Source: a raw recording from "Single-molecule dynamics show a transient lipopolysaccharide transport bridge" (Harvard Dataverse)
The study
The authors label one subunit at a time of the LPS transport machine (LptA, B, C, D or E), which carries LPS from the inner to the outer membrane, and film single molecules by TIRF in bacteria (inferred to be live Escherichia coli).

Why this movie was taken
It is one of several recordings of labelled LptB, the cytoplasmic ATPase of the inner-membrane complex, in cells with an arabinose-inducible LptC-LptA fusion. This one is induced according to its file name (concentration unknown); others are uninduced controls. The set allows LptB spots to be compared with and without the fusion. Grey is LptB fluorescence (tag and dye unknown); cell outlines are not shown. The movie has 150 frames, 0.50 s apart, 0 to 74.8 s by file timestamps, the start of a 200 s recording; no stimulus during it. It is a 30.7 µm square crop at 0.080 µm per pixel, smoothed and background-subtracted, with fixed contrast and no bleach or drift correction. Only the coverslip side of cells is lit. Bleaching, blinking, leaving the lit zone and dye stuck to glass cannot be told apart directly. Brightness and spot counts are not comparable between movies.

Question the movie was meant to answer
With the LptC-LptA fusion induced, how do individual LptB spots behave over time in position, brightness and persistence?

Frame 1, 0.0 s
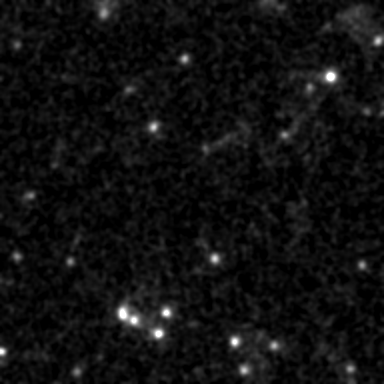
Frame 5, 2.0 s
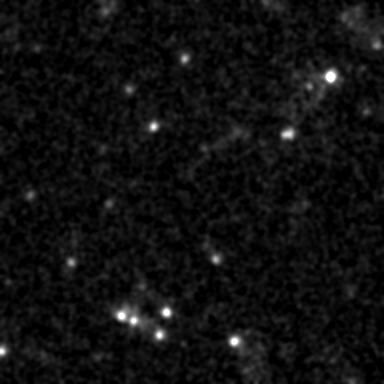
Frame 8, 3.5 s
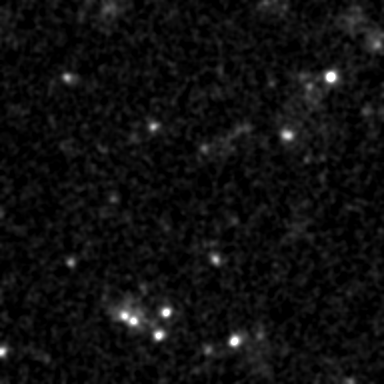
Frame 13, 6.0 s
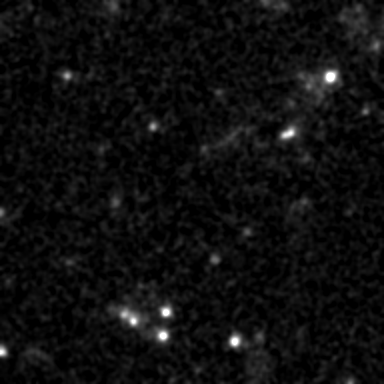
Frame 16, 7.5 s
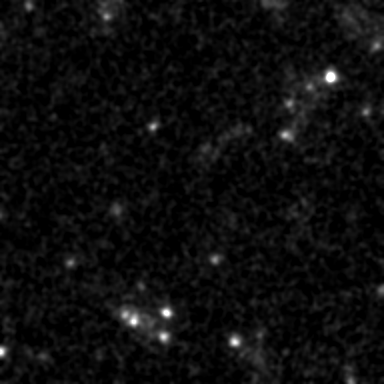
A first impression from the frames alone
A dim class of fixed LptB spots lasts the whole movie while most bright ones go dark. Seen: at least four dim spots can be found, with gaps and flicker, at the same places from near 0 s to about 73 s. Two of them (upper left and mid-field) start clearly brighter, then sit at a low fluctuating level. Most bright anchored spots end abruptly. One single dye should bleach in one step rather than settle at a dim plateau. Inference: these may be anchors visited by LptB for less than one exposure, so their average light stays dim but is constantly renewed. Fixed emitters partly outside the lit zone, impurities, or autofluorescent cell features would look similar.

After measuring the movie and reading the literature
Dim lasting spots show no LptB turnover
Four faint fixed spots last the whole movie, but two of the four shine too steadily to be refilled by LptB visits of 10 ms or longer and the other two fade and flicker, so ordinary background light or stuck dye is more likely, although no unlabelled control could be checked.

The tests that would settle this, unlabelled cells, bare glass or faster filming, are not available. What can be tested goes against the idea that these dim spots are docking places constantly refilled with LptB, without fully excluding it.

The spots are real: 4 of 4 keep their places and never fall to background in 150 frames. The reported gaps do not hold for them. They also divide in two. The right-hand spot and the one above the crowded group are flat from 25 s onward, after an early rise. The upper-left and mid-field spots fade by more than half and flicker slowly.

Refilling by visits should make light noisy, and should weaken as labelled LptB bleaches. Simulated visits with matching average light produce too much variance for the spot above the group at 10 ms and longer, and for the right-hand spot clearly at 30 ms and longer (at 10 ms for its measured value, but its uncertainty overlaps the most lenient case). Visits of a millisecond or two would escape. From 30-45 s to 60-75 s, detections away from persistent sites fell by about 60-70%, whereas the two steady spots changed by -8% over 25-75 s, with at most a 20% fall allowed. Detections are a proxy for the pool, so an unseen reserve remains possible.

A photostable emitter is the simpler inference. It is not simply ordinary cell glow: spot-free haze fades in all six movies, although one nearby rod was nearly constant. Debris, impurity or local autofluorescence are all still open.

The fading pair fits several dyes fixed together. Upper left sits on apparently empty ground; mid-field is ambiguous. Real LptB clusters or a switching dye are possible. Dye switching is documented in E. coli, but this dye is unknown.

With a point-like filter, 22 of 56 dim persistent spots were flat, in 5 of 6 movies: 6 of 23 with arabinose and 16 of 33 without. One induced movie had none of 3. The fusion is therefore not needed. The difference in shares is dominated by one crowded movie and I draw nothing from it. The noise simulations apply only to two spots, not to all 22.

The record warns of stuck dye and names no dim class; the paper could not be opened. Impurities that imitate molecules are the nearest known case, and replenishment that defeats bleaching is known from engineered labels. Practical value: inspect or filter very persistent dim spots before measuring LptB lifetimes.

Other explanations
1. Sites refilled by brief LptB visits: about 5% for the steady pair, 8% for the fading pair. Simulated visits with the same mean light, dye brightness 60 or 100 and noise variance 50-110 give, at 10 ms, lower 95% limits of 154-266 (right) and 125-223 (above), against observed 136 and 75. The right-hand spot's own interval reaches 175 and overlaps the most lenient 10 ms settings, so exclusion there is firm only from about 30 ms (lower limit 372 or more); above is excluded at 10 ms throughout. At 5 ms right is not excluded at brightness 60; at 1-2 ms neither is. An unbleached reservoir with millisecond visits escapes. UL and mid flicker enough for visits, but blinking predicts that too.
2. Real immobile LptB clusters bleaching gradually at UL and mid: 15%. Decay fits; lack of a visible cell at UL speaks against.
3. One photoswitching dye at UL or mid: 10%. Flicker fits; no dark frame and gradual fall speak against.
4. LptB at the edge of the lit zone: 8%. Weak light slows bleaching; not tested.
5. Display, duplicate-frame or drift artefact making the spots: under 2%.
Per-rival judgements, not a partition.

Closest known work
PMC6210800 (opened at passages), nearest to my reading: fluorescent impurities are a long-standing cause of misidentified single molecules. Differs: spectral localization microscopy on glass, no bacteria.
PMC10946581 (opened at passages), nearest to the proposed mechanism: transient label binding replenishes a target for over an hour. Differs: engineered DNA labels with replaced solution.
PMC11301680 (opened at passages): TMR photoswitches often, JFX650 is photostable, in live E. coli MutS-HaloTag. Differs: other protein; dye here unknown.
PMC6536506 (opened at passages): HaloTag-TMR counting in E. coli with false positives considered. Differs: not persistence.
Left as new: only the count of flat dim spots in this dataset.

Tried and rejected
Corrected from my first version: the 97% fall in detections was biased, because it removed sites found in late frames; recounting by occupancy over the whole movie gives 14.4 to 2.3 or 8.2 to 1.9 per frame. Also dropped: that bacterial haze in general does not bleach, and the right rod end as a steady spot, since it was only 14 and 29 units in the first 10 s before a bright visitor. The first all-movie counts included haze texture and are replaced by point-like counts. The haze-noise fit is extrapolated above 46 units, so simulations with several assumed noise levels replace it; noise and dye brightness remain assumptions. Noise of flat spots relative to haze was 1.02-1.23 over the movies, so not all match haze. Shared flicker rejected: detrended correlations within ±0.13. Checks and part of 32 failed and were rerun.
Processing: smoothing correlates pixels and the fixed contrast clips dark pixels at zero (35% of values in main); static background subtraction cannot create a fixed flickering point but could shift faint levels. Averaging selects persistent places, so the traces, not averages, carry the claims; only 0.05% of pixel values saturate.

